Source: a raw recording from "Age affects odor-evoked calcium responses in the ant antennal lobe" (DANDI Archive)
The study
The authors image the antennal lobe of living clonal raider ants (Ooceraea biroi) during odour stimulation and ask whether odour coding differs between nurse-like ants about two weeks old and forager-like ants about two months old. Five general odorants, two alarm pheromones (each at 3% or 48% in paraffin oil) and the solvent were used.

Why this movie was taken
It is one of many recordings in that comparison, not chosen for what it shows. A 60-day-old worker received 48% isopropanol, a general odorant, triggered from 2.4 to 7.4 s. GCaMP6s, brighter when calcium rises, is in Orco-positive olfactory sensory neurons, whose axons end in the glomeruli. Right antennal lobe; up is lateral, right is anterior. Two-photon, 40 volumes 1.21 s apart, 0 to 47.18 s; 0.385 µm per pixel, each panel about 148 µm wide. Top: mean of 4 planes 25-70 µm deep; bottom: mean of 4 planes 85-130 µm deep. Left: fluorescence; right: change from the first 3 volumes (dark grey none, brighter a rise, black a fall). Only 8 of 33 planes are used, so some glomeruli are missed. Planes were aligned in x and y only: depth shifts can cause mottling or flicker, and bleaching slow dimming.

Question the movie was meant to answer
Does calcium in the antennal lobe change around the isopropanol stimulus in this older ant, and if so where, when and for how long?

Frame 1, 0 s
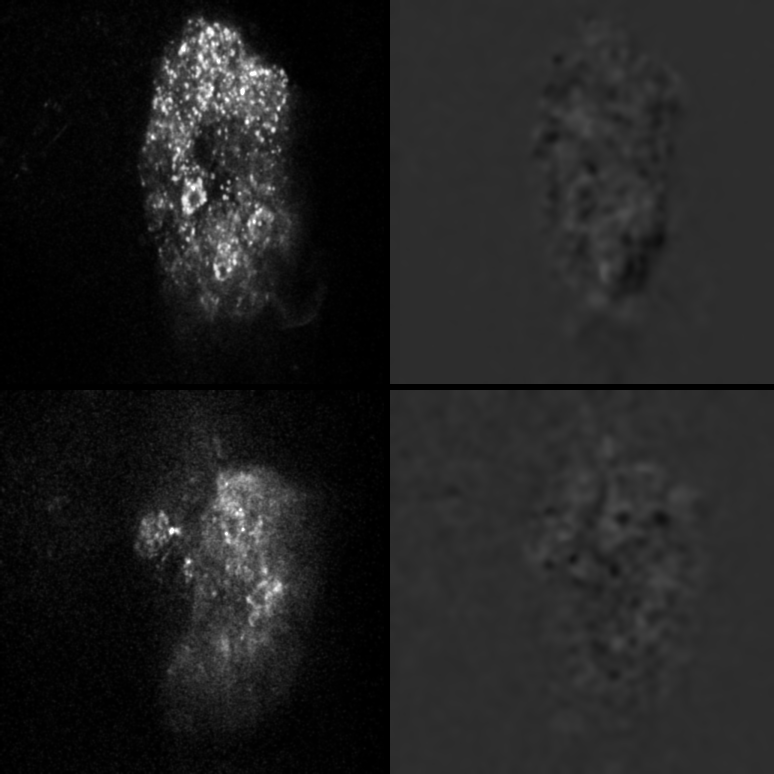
The axon terminals of olfactory sensory neurons fill this ant's right antennal lobe, the first odour relay in its brain. In the antenna, these neurons express odorant receptors that pair with Orco to form cation channels. In insects generally, neurons sharing a receptor send their axons to the same glomerulus, where they excite projection neurons and exchange signals with local interneurons. Spikes reaching the terminals open calcium channels, so GCaMP6s here reports sensory input rather than the lobe's output. The experiment asks which glomeruli isopropanol recruits, and for how long, in a forager-aged worker.

At 0 s no odour has been triggered, and the lobe is at rest. Resting GCaMP6s already outlines its anatomy: labelled terminals pack the shallow lobe as dense puncta, and several medial glomeruli have brighter rims around dimmer centres, probably because sensory axons concentrate at the periphery. The dark central gap is probably neuropil or tracts with few Orco-positive axons. Deeper, one glomerulus lies apart, posterior to the main mass. The change map shows only fine, mixed rises and falls, with no whole glomerulus standing out. This volume belongs to its own baseline, so the mottling probably reflects noise and slight movement, including at the anterior-medial edge.

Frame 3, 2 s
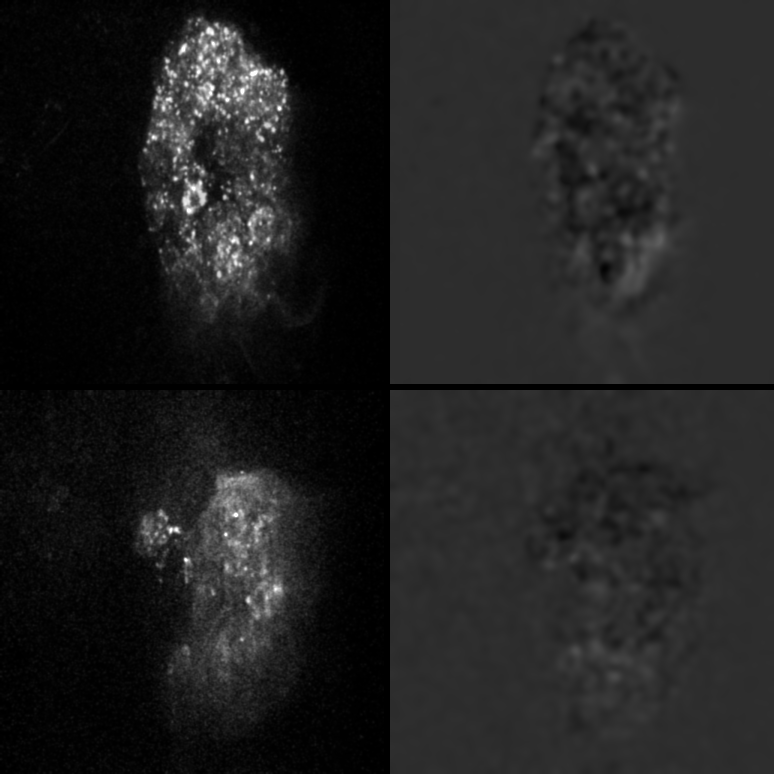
The sensory terminals still show no convincing odour response. This third volume, labelled 2 s, begins about when the odour is triggered, and isopropanol must still reach the antenna, open the receptor channels and drive spikes to the lobe. The anterior-medial edge, below its mean at 0 s, now lies above it, while a neighbouring medial patch falls and much of the shallow lobe dips slightly. Because all three volumes define the baseline, their deviations must cancel, so the reversal is partly built in.

A small depth shift is the likelier cause: the medial glomeruli lose some of their clear rims and look more filled, as if cut at another level. Deeper, the separate posterior glomerulus and the main mass show only weak, mixed changes. A very early calcium rise at the edge cannot be excluded, but persistence alone would not prove it, since displaced tissue can also stay bright. Sensory input would need to fill a territory that keeps its anatomy, and to follow the odour in time.

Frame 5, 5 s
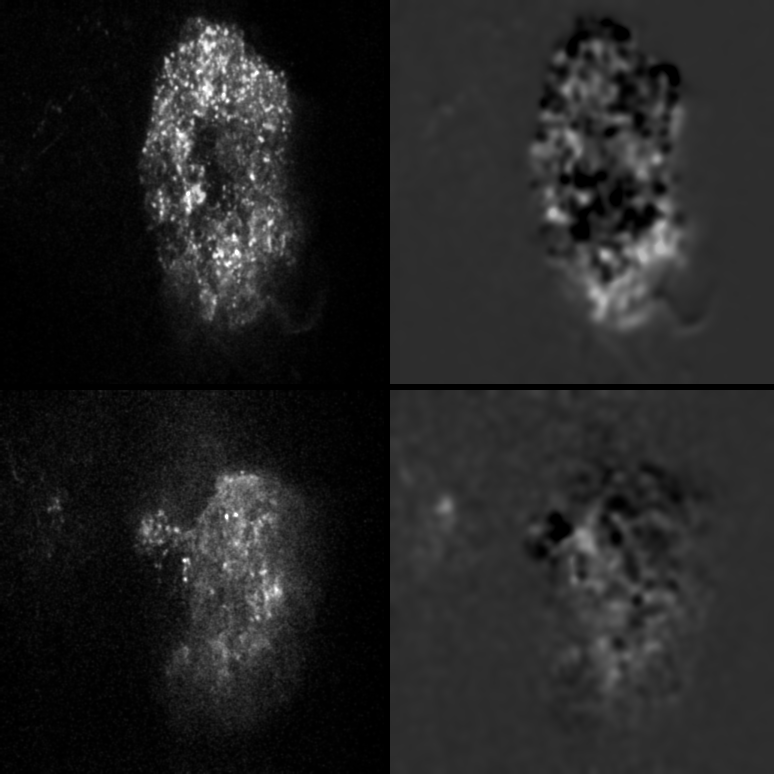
About 2.4 s into the odour command, isopropanol-driven input is probably reaching a shallow lateral glomerulus, while the brain also shifts under the imaging planes. This compact territory, about 10 µm across, is up by about 8% at 4 s and nearly 20% at 5 s, and its cluster of puncta stays recognisable as it brightens. A rise confined to one territory is expected when terminals sharing a receptor admit calcium together. Fine fibres outside the lobe, posteriorly, rise by about 30%, and a faint structure farther posterior, already visible at 2 s, nearly doubles in brightness. Their identity is unknown, but calcium could be rising in them too.

Much of the mottling elsewhere has another cause. The anterior-medial edge strengthens and its rise spreads to the medial tip, but ring-shaped medial glomeruli lose their rims and the curved fibre beyond the medial end leaves paired bright and dark traces, as if the tissue moved in depth. Deeper, the separate posterior glomerulus dims while a strand joining it to the main mass, probably its axons, comes into view. Odour-driven presynaptic inhibition could lower terminal calcium, but these falls mix with rises on the scale of puncta. Because displacement and odour input begin together, the lateral rise will be convincing only if it fades on its own schedule.

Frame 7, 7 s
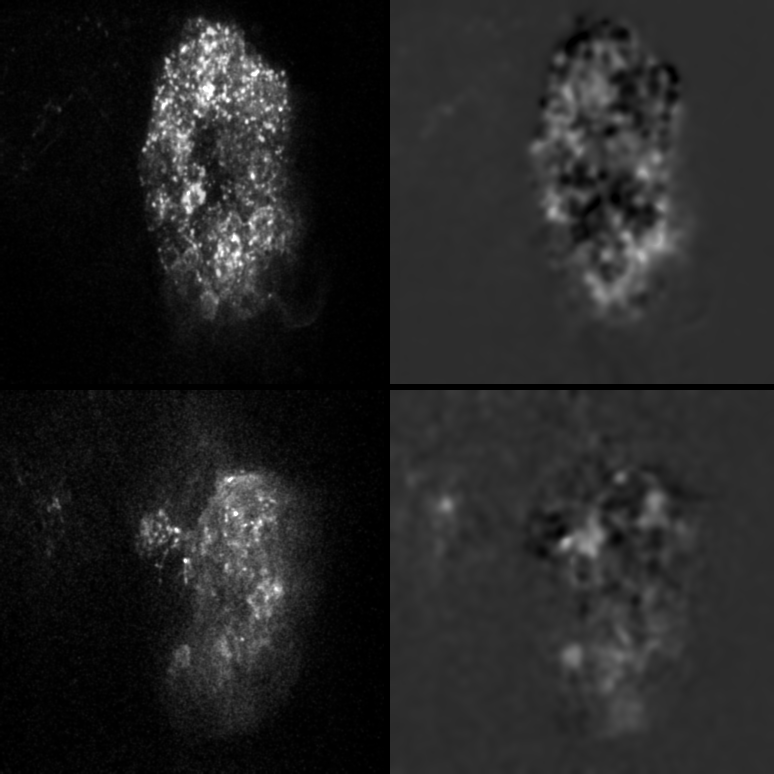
By the end of the odour command, the shallow lateral glomerulus carries the clearest isopropanol-driven input, up about 27% at 6 s and 30% at 7 s. A smaller territory at the lobe's posterior-lateral margin rises by about as much. The posterior fibres are now more than half brighter than at rest, and the far-posterior structure has about doubled. The lobe meanwhile moves slightly back towards its baseline appearance: the curved fibre's paired trace nearly vanishes, ringed medial glomeruli partly reappear and the medial-tip rise shrinks. The lateral glomerulus grows while the displacement eases, which favours calcium entry through spiking terminals over refocusing.

The deep lobe is harder to read. A small, round posterior-medial glomerulus brightens as a unit by 6 s and stays bright at 7 s, and a compact anterior-lateral patch emerges over the same interval. Both have the size of glomeruli and a delay that odour travel could explain, but new curved contours at the deep lateral edge show that the optical section has changed there too. The anterior-medial edge of the shallow lobe remains raised, probably because the displacement is only partly undone. The separate posterior glomerulus recovers little, so neither shift nor presynaptic inhibition can be excluded there.

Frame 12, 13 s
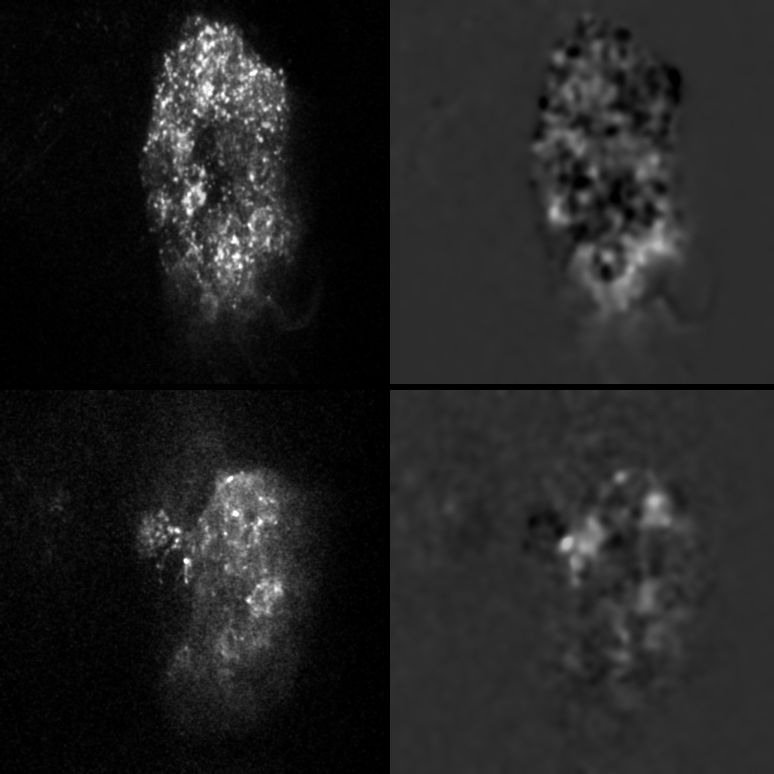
Nearly six seconds after the odour command ended, isopropanol-driven calcium is slowly leaving the shallow lateral glomerulus, which falls from about 29% above baseline at 8 s to 21% at 13 s. The posterior-lateral territory declines more raggedly, while the posterior fibres and the far-posterior structure lose most of their rise. Calcium clearance and the indicator alone should act faster, so lingering odour or continued receptor firing probably prolongs the signal. In *Drosophila*, 5 s odour stimuli also recruit a delayed calcium component from intracellular stores in these terminals (PMC3226658).

The deep anterior-lateral patch behaves differently. It climbs to about 55% by 10 s, after the odour command ended, and then holds near 50%. A lasting change of depth could sustain it: the strand beside the separate posterior glomerulus stays bright, and that glomerulus darkens again before partly recovering. A ringed anterior glomerulus, more medial in the deep lobe, also rises by 10 s and stays weakly raised. The small posterior-medial glomerulus loses most of its rise by 8 s, abruptly for GCaMP6s and with a blurred outline, so I now doubt the unit-like calcium response suggested at 7 s. In the shallow lobe, the medial tip rises, fades and rises again, while the fibre's trace returns by 13 s, favouring movement there.

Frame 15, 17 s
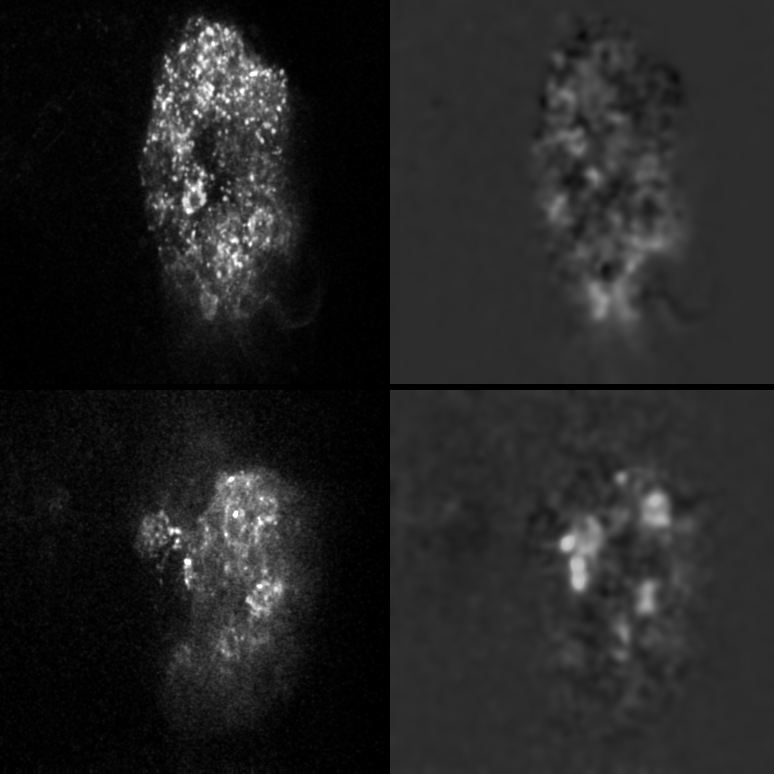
Ten seconds after the odour command ended, the shallow lateral glomerulus still holds a fading isopropanol response, now about 13% above baseline. The lobe has meanwhile moved back close to its baseline appearance: the scattered falls weaken and the anterior-medial edge fades. If displacement had caused the lateral rise, it should have gone with them, so residual calcium or weak continued receptor firing is likelier. The posterior fibres and the far-posterior structure have returned to about baseline or just below.

The deep anterior-lateral patch is not settling back in this way; it is slightly stronger at 17 s than at 13 s. Sustained firing of its receptor neurons could do this, but nearby structures suggest a lasting depth shift contributes. The beaded strand beside the separate posterior glomerulus, probably sensory axons, brightens and lengthens medially from 13 to 17 s, as if more of it were entering focus. The ringed anterior glomerulus also sharpens and strengthens. At the medial tip, small glomerular outlines sharpen at 17 s as the fluorescence rises again, which favours refocusing over renewed sensory input.

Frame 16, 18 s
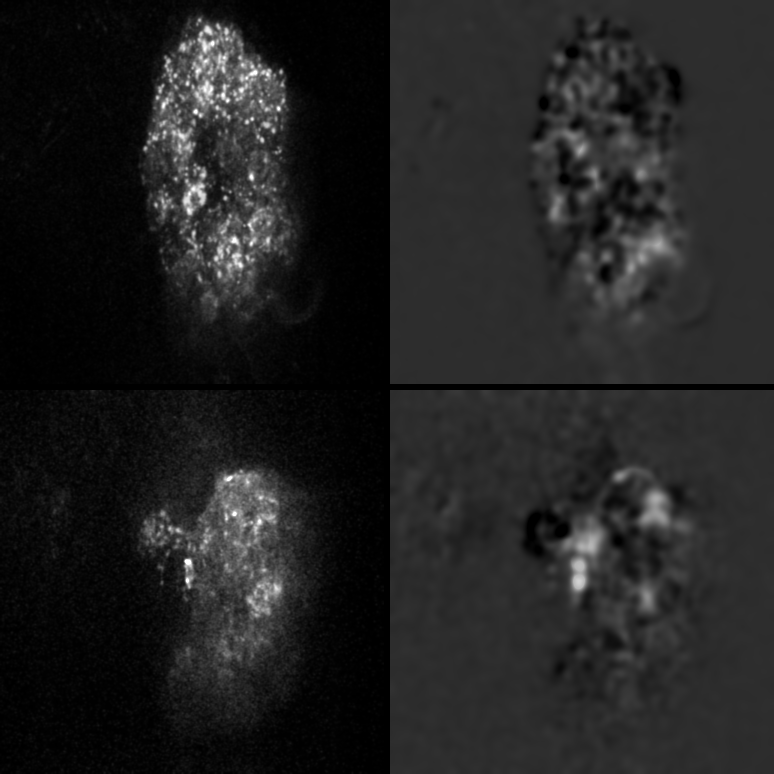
The brain has probably shifted again within this single volume, about 11 s after the odour command ended. The shallow lateral glomerulus hardly notices: it stays about 12% above baseline, as a slowly clearing calcium signal should when the tissue around it jumps. The medial-tip rise instead falls by more than half in about 1.2 s, fast for GCaMP6s clearance, and the small glomerular outlines there blur with it, as expected if those terminals left focus. A thin bright arc now traces the lateral margin of the deep lobe, a sign of displaced tissue rather than of one glomerulus filling with calcium.

The separate posterior glomerulus darkens sharply, mostly around its rim, while the strand beside it loses its lateral bead but keeps its medial part. Presynaptic inhibition could lower terminal calcium, but would not explain both changes as simply as movement does. The deep anterior-lateral patch weakens slightly and changes outline, so its shape is not stable. Its persistence through this shift leaves prolonged receptor-neuron input possible, but it lacks the smooth decline seen in the lateral glomerulus.

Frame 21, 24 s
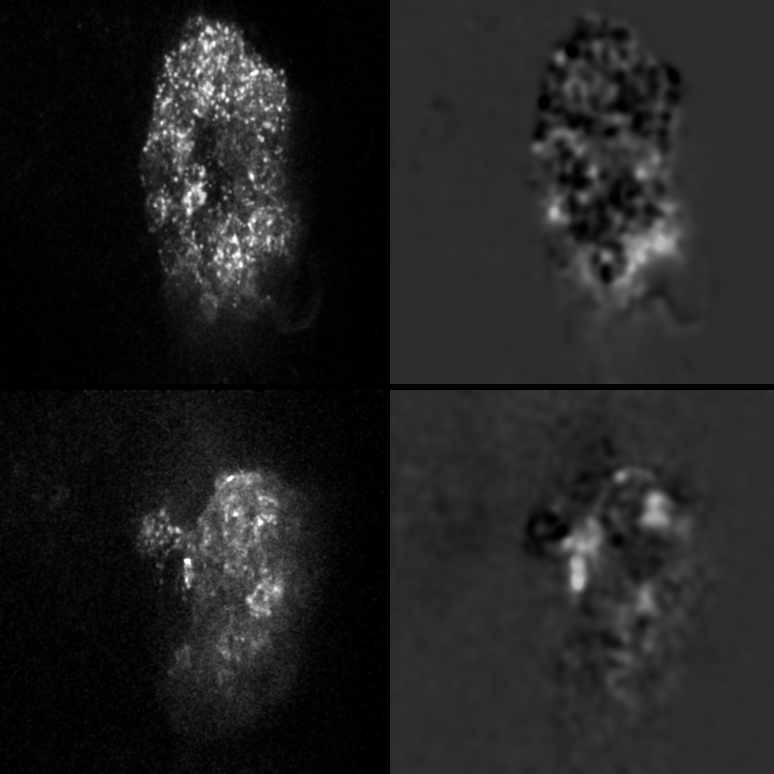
Seventeen seconds after the odour command ended, the isopropanol response of the shallow lateral glomerulus has nearly decayed, to about 7% above baseline. The lobe now sits much as it did at 6 and 7 s, with similar mottling, yet this glomerulus is more than 20 percentage points dimmer. The same tissue position without the same brightness argues strongly that the earlier rise was calcium and not focus. Slow returns lasting seconds after odour offset are also known from projection neurons in another ant (PMC2841603), although those lie downstream of the terminals imaged here.

The deep anterior-lateral patch shows no such decay. It keeps nearly the same strength and two-lobed shape from 18 to 24 s, even as the arc on the lateral margin fades and returns and the separate posterior glomerulus partly recovers, then fluctuates. The bright strand, probably axons newly in focus, persists just as long, so a lasting depth offset is at least as likely as continued firing. In the shallow lobe, the anterior-medial edge strengthens again from 19 s. The curved fibre's paired trace returns and the nearby ringed glomerulus loses its clear rim, so refocusing explains this better than late sensory input. Falls also spread among the lateral puncta, probably from displacement with some bleaching.

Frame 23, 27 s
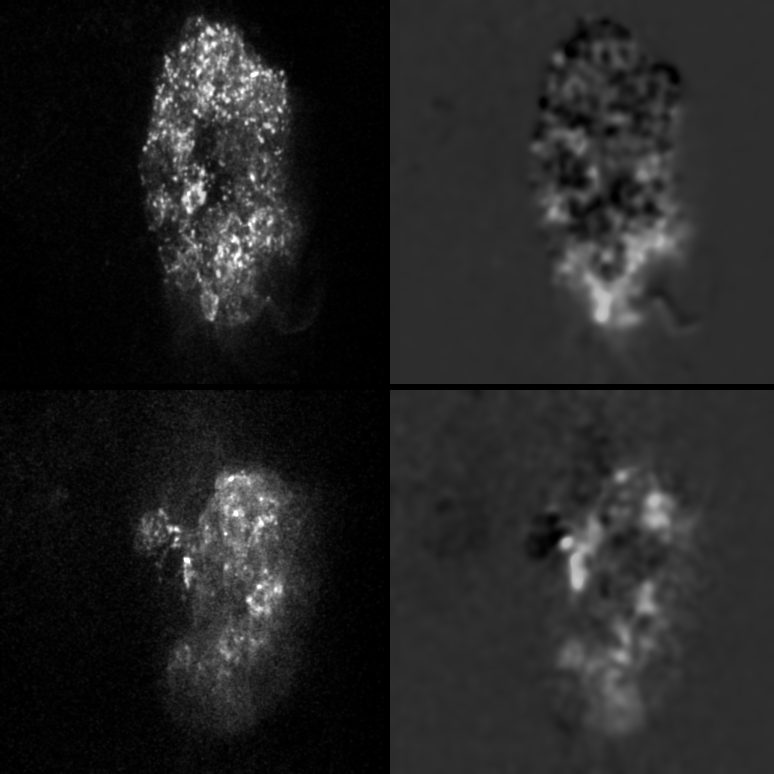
The brain most likely jumps between 25 and 27 s, towards a position like the one it held at 17 s; renewed sensory input is less likely nearly 20 s after the odour command ended. The lobe barely changes from 24 to 25 s. Then, within one volume, the medial-tip rise returns while a small glomerulus there regains a clear outline, and the lateral bead of the strand beside the separate posterior glomerulus brightens; that bead was lost at 18 s, partly returned, and faded again by 23 s. A diffuse rise also spreads through the deep medial lobe, perhaps from the same tip tissue lying nearer these planes. Spontaneous receptor-neuron firing could raise calcium this fast, but would not bring anatomy into focus at both depths. The shallow lateral glomerulus stays about 5% above baseline through the jump, so its remaining signal still follows slow clearance. The cause of the jumps is unseen; muscle or gut movement is a guess.

The deep anterior-lateral patch keeps its two lobes and nearly its strength through this jump, as at 18 s. It is thus less sensitive to these jumps than the medial tip, but a slower, lasting offset could still sustain it.

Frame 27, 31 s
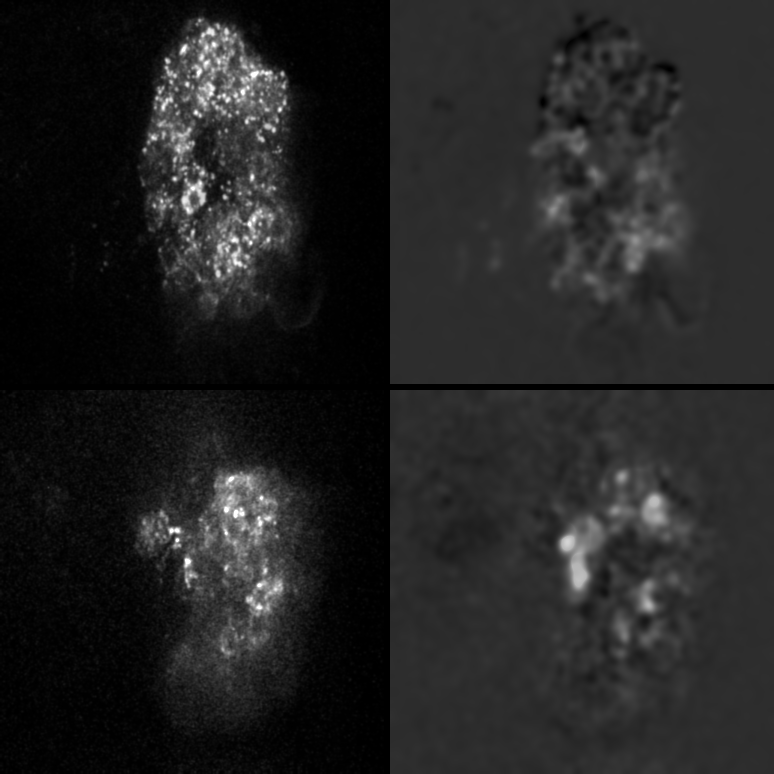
The brain is probably still shifting in steps, and nothing here looks like new isopropanol-driven input 24 s after the odour command ended. The medial-tip rise collapses within one volume by 28 s, partly returns at 30 s and shrinks again at 31 s. The deep medial rise also fades mostly by 28 s, supporting a shared displacement.

From 30 to 31 s the section changes again: fine fibres outside the posterior lobe, first faint at 30 s, persist, deep medial glomeruli show clearer rims, and the separate posterior glomerulus returns close to baseline. A rounded territory beside the strand also becomes clearer, more likely a glomerulus entering focus than late calcium entry. Falls among the shallow lateral puncta weaken together; bleaching cannot reverse, so it was not their main cause, as I allowed at 24 s.

The deep anterior-lateral patch stays raised, but its two lobes merge into a more compact shape by 31 s. Depth therefore affects its outline, leaving prolonged receptor-neuron firing possible but unproven.

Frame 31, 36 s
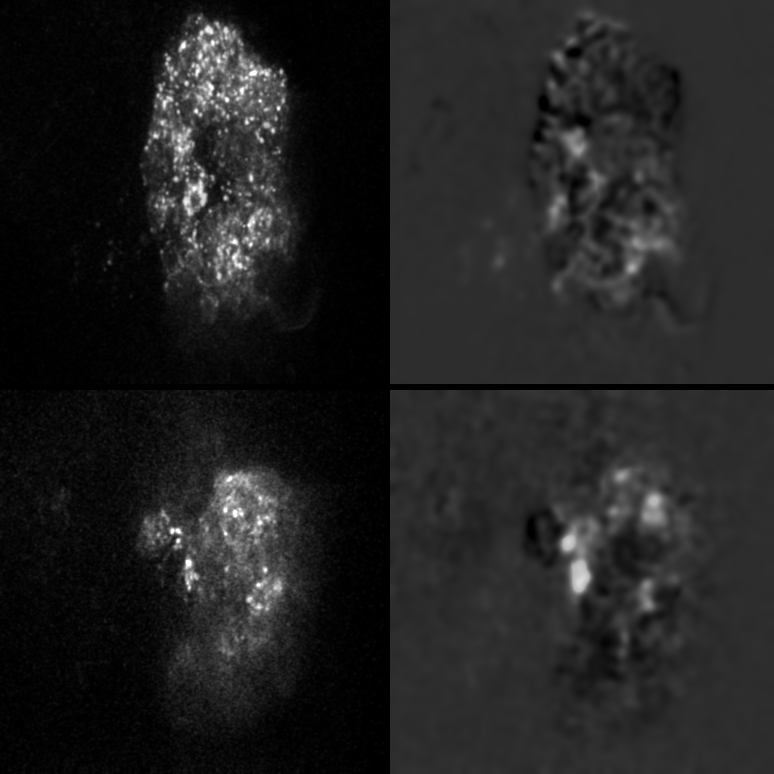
The brain probably shifts again between 34 and 36 s, and the lobe gives no sign of fresh isopropanol-driven input 29 s after the odour command ended. The shallow lateral glomerulus is now back at its baseline, so its odour response has ended. The medial tip brightens at 33 s and loses that rise by 34 s, repeating the brief excursions seen earlier. By 35 s, the separate posterior glomerulus darkens as the shallow ringed glomerulus gains curved bright and dark traces. Both persist at 36 s, while deep medial glomeruli lose their clear rims and fall below baseline. Presynaptic inhibition could lower calcium in some terminals, but would not redraw outlines at both depths.

The rounded territory beside the strand fades, supporting its earlier appearance as a change of focus, while the strand's medial part stays bright. The deep anterior-lateral patch weakens modestly and looks two-lobed again, so its merger at 31 s was reversible. Its dimming could be late calcium clearance, but coming with this shift, it cannot serve as an odour offset for the patch.

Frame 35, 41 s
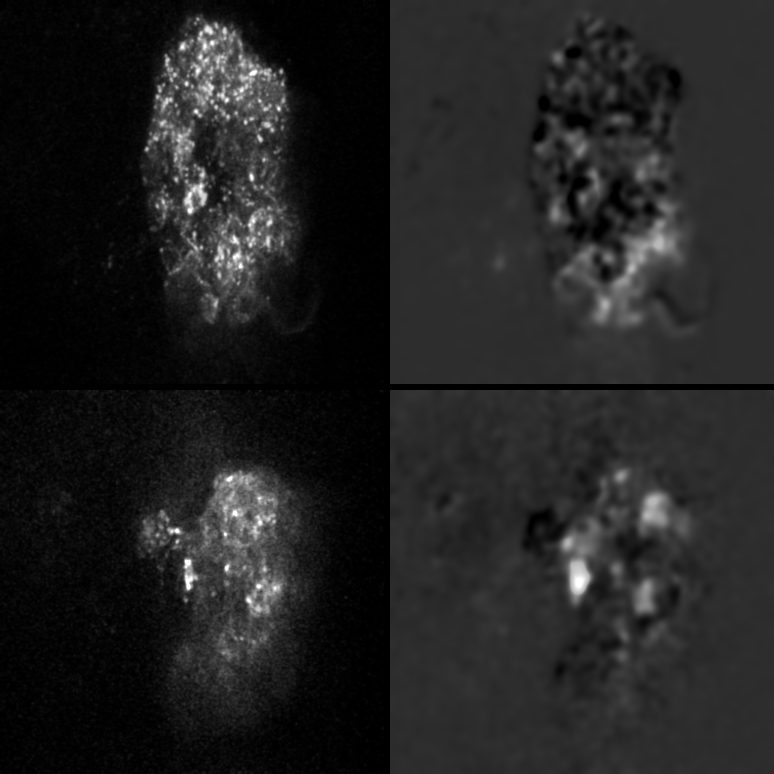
The brain probably moves back towards its baseline position and then jumps away again, with no convincing sign of new isopropanol-driven input 34 s after the odour command ended. Falls across the shallow lobe ease at 38 and 39 s, return at 40 s and deepen sharply at 41 s, when the medial tip and anterior-medial edge brighten strongly. Lateral inhibition could in principle pair such gains and losses, but the falls are puncta-sized, and small glomerular outlines sharpen at the tip while the shallow ringed glomerulus loses its clear centre.

Deeper, the strand's lateral bead fades by 40 s while its medial part stays bright. At 27 s that bead returned with the tip rise, so my idea of jumps back to a shared position was too simple; the tissue probably tilts or deforms. The ringed anterior glomerulus brightens again at 40 s, but probably by refocusing. The anterior-lateral patch keeps its two lobes and strength, still without the decay that would identify an odour response.

